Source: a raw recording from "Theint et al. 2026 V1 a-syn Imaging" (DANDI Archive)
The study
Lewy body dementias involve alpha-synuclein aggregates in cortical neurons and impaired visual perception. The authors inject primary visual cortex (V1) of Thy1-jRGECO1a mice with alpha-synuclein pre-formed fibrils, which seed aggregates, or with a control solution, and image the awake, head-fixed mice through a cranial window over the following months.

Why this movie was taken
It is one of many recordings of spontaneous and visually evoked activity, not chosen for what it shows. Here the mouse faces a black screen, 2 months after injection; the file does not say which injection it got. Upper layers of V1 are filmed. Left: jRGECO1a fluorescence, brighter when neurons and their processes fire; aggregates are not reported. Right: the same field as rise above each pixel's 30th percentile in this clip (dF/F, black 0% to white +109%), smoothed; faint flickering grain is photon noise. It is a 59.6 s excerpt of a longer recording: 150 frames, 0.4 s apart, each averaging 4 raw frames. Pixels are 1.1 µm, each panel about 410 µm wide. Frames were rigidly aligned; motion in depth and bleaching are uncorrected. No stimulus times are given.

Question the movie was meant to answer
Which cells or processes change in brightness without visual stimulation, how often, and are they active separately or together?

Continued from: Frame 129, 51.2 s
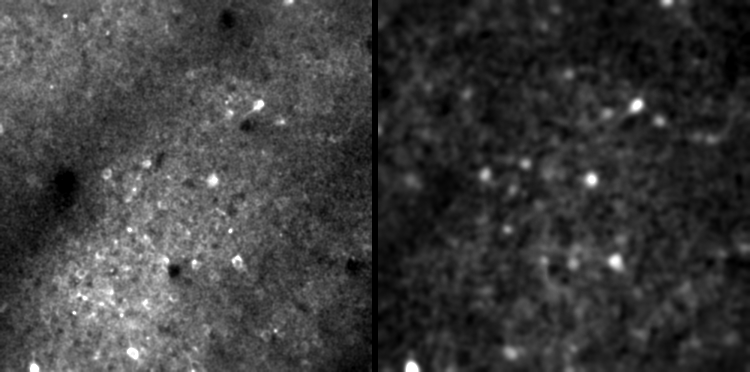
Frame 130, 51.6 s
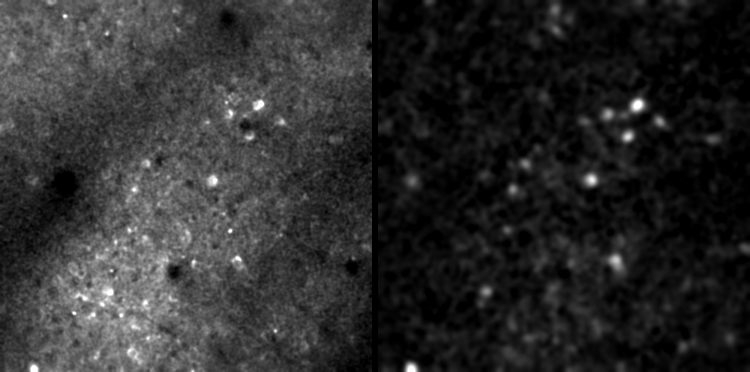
The strongest broad coactivation collapses within 0.4 s: the neuropil falls from about 15% to 6% above baseline, while several somata keep strong signals. The upper-right soma stays very bright although its process dims, and the central ring dims only slightly. Both are probably still firing as the shared drive wanes, because this indicator would otherwise lose most of its signal in 0.4 s. The lower-edge soma also persists, and the cell right of the central vessel loses about a third of its signal.

Activity now concentrates in the upper right, where a neighbour of the bright soma stays active and a crescent-shaped profile, probably the edge of a soma, appears against the small vessel there. A compact lower-left source rises too.

Slight tissue movement accompanies this turnover. The vessel in the shadow stays displaced, and fine resting structure across the field remains slightly altered, as if the plane had settled at a slightly different depth. That could help bring in the vessel-edge profile. It does not explain the collapse of the neuropil, and the ring beside the lower-right punctum keeps its outline.

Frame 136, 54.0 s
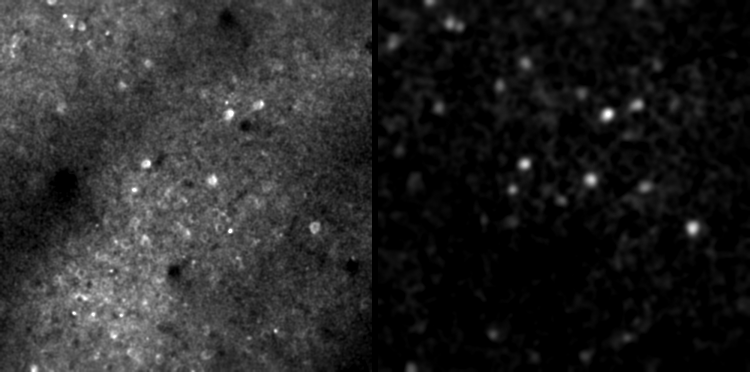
After the broad event, V1 settles into a small set of somata that stay active for about two seconds, rather than handing firing on to new cells every few frames. The neuropil is mostly quiet but rises again briefly, by about 7% across the field, at 52.8 s. The bright upper-right soma stays strong through 52.8 s, then fades, as its neighbour, active throughout, becomes the stronger of the two from 53.2 s. A compact soma beside a small vessel peaks at 52.4 s, dips and peaks again at 53.6 s. A ring-shaped soma near the right edge appears at 52.4 s, dims at 53.2 s and rebrightens at 53.6 s, and the central ring recovers at 52.8 s after dimming. Such repeats suggest renewed spike bursts, perhaps under lingering drive with cell-specific timing.

The lower-edge soma fades gradually and the lower field is nearly silent by 54.0 s, while upper-left somata brighten. The vessel in the shadow is still displaced and fine structure remains slightly altered, so the plane has probably stayed at a slightly different depth since 51.2 s. A steady offset could favour some cells over others but would not produce these repeated peaks in place, which are more likely firing.

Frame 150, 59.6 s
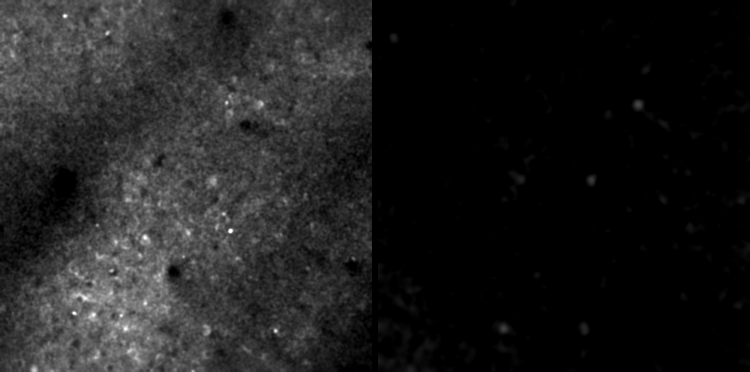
A few somata keep firing with independent timing, mostly outside weak neuropil rises, before V1 falls to its deepest quiet of the clip. The stronger upper-right soma stays near its maximum from 54.4 to 55.6 s, is weak from 56.4 to 57.2 s and strong again at 57.6 s, while the central ring dims at 54.8 s, recovers to a peak at 56.4 s and stays active to 58.4 s. The right-edge ring fades by 55.2 s, then fires again at 56.4 s and very strongly at 56.8 s. These offset rebounds suggest renewed spike bursts, with each cell's inputs setting its timing. The neuropil is raised at 56.8 and 57.6 s but recruits few somata.

The right-edge ring fades over 0.8 s after its peak and is near its resting level by 57.6 s, when it can hardly be seen; it was equally hard to see before it first fired, so this is an ordinary decay. By 59.6 s only faint sources remain, including the central ring. Shared input has probably waned. The last frame is the dimmest of the clip but only just, since similar lows occur at 0.4 and 22.8 s, and resting brightness shows no decline over the minute, so bleaching is an unlikely cause of this silence.

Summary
V1 neurons, probably layer 2/3 pyramidal cells, turn spike bursts into calcium rises that jRGECO1a reports. In Thy1-jRGECO1a mice the signal halves in under 0.2 s once firing stops (PMC6181368), so many transients here last a single 0.4 s frame, and those lasting a second or more probably reflect continued firing. Without visual input, this network alternated between near silence (12.4, 26.4 s), sparse firing in changing sets of somata, and broader coactivations. The clearest built from 8.0 s, peaked with about fifteen somata at 8.8 s and broke up by 10.4 s; a smaller one followed at 18.4 s. Another ran from 38.8 to 41.2 s, ending in a local lower-central group, and the strongest shared rise, with neuropil about 15% above baseline everywhere, came at 51.2 s. Slight tissue displacement accompanied these last two. Between events, single cells fired very strongly against quiet neuropil (28.8, 46.8 s), and some fired repeatedly. Scattered recruitment suggests shared drive, perhaps arousal or movement, with each cell's own inputs setting its timing. The clip ends at a brief deep quiet (59.6 s) that bleaching does not explain.

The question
The movie largely answers this. Scattered somata, some compact profiles and streaks that may be dendrites or axons, and the neuropil all change in brightness without visual stimulation. About 120 sources rose clearly at least once. Most did so only once or twice in the minute, a few up to eight or nine times, and about 60% of these episodes lasted one frame. At least one source was clearly active in some 80-90% of frames. Somata are active alone or in small groups (0.0, 28.8, 46.8 s) and together across hundreds of micrometres (8.8, 40.0, 51.2 s). At 8.8-9.2 s and, more narrowly, at 40.0 s, more sources were active than unrelated firing at their own rates would give; 51.2 s passes this test only with a lenient threshold for activity, and smaller groups could be coincidence. Spike rates cannot be given, because 0.4 s frames merge spikes and weak transients are missed. Resting structure changed slightly at 39.2-40.0 s and from 51.2 s on, which may hide or reveal some cells there; elsewhere it was largely stable. The movie cannot show an effect of alpha-synuclein.

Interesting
1. Neuropil and somatic activity partly dissociate: the neuropil rose about 9% with no strongly active soma at 25.6 s, whereas single somata fired against quiet neuropil at 28.8 and 46.8 s, although over the whole clip more somata are active when the neuropil is raised. Puncta stay constant during the rises, so illumination is not the cause. Incoming axons or subthreshold dendritic calcium may dominate neuropil signals. Moderately sure; soma-targeted and axon-targeted indicators would test this.

2. Two broad coactivations (39.2, 51.2 s) coincided with small tissue displacements, but the one at 8.8 s did not. Somatic firing came before the displacement at 38.8 s, and the neuropil was rising before it at 50.4 s. Movement may both displace cortex and accompany V1 activity, yet in other work locomotion hardly drives V1 excitatory cells in darkness (PMC5030095), so arousal or another input may matter more. The coincidence is fairly convincing, the cause unknown. Recording running and pupil size with a static fluorophore would separate these.

3. Several puncta persist from 0.0 to 59.6 s and do not follow the neuropil. They are probably jRGECO1a accumulated in lysosomes, which is reported in V1 neurons (PMC4846379) and in Thy1-jRGECO1a mice (PMC6181368), though lipofuscin is possible. Their persistence is clear, their identity a guess; spectral imaging and LAMP1 staining would test it.

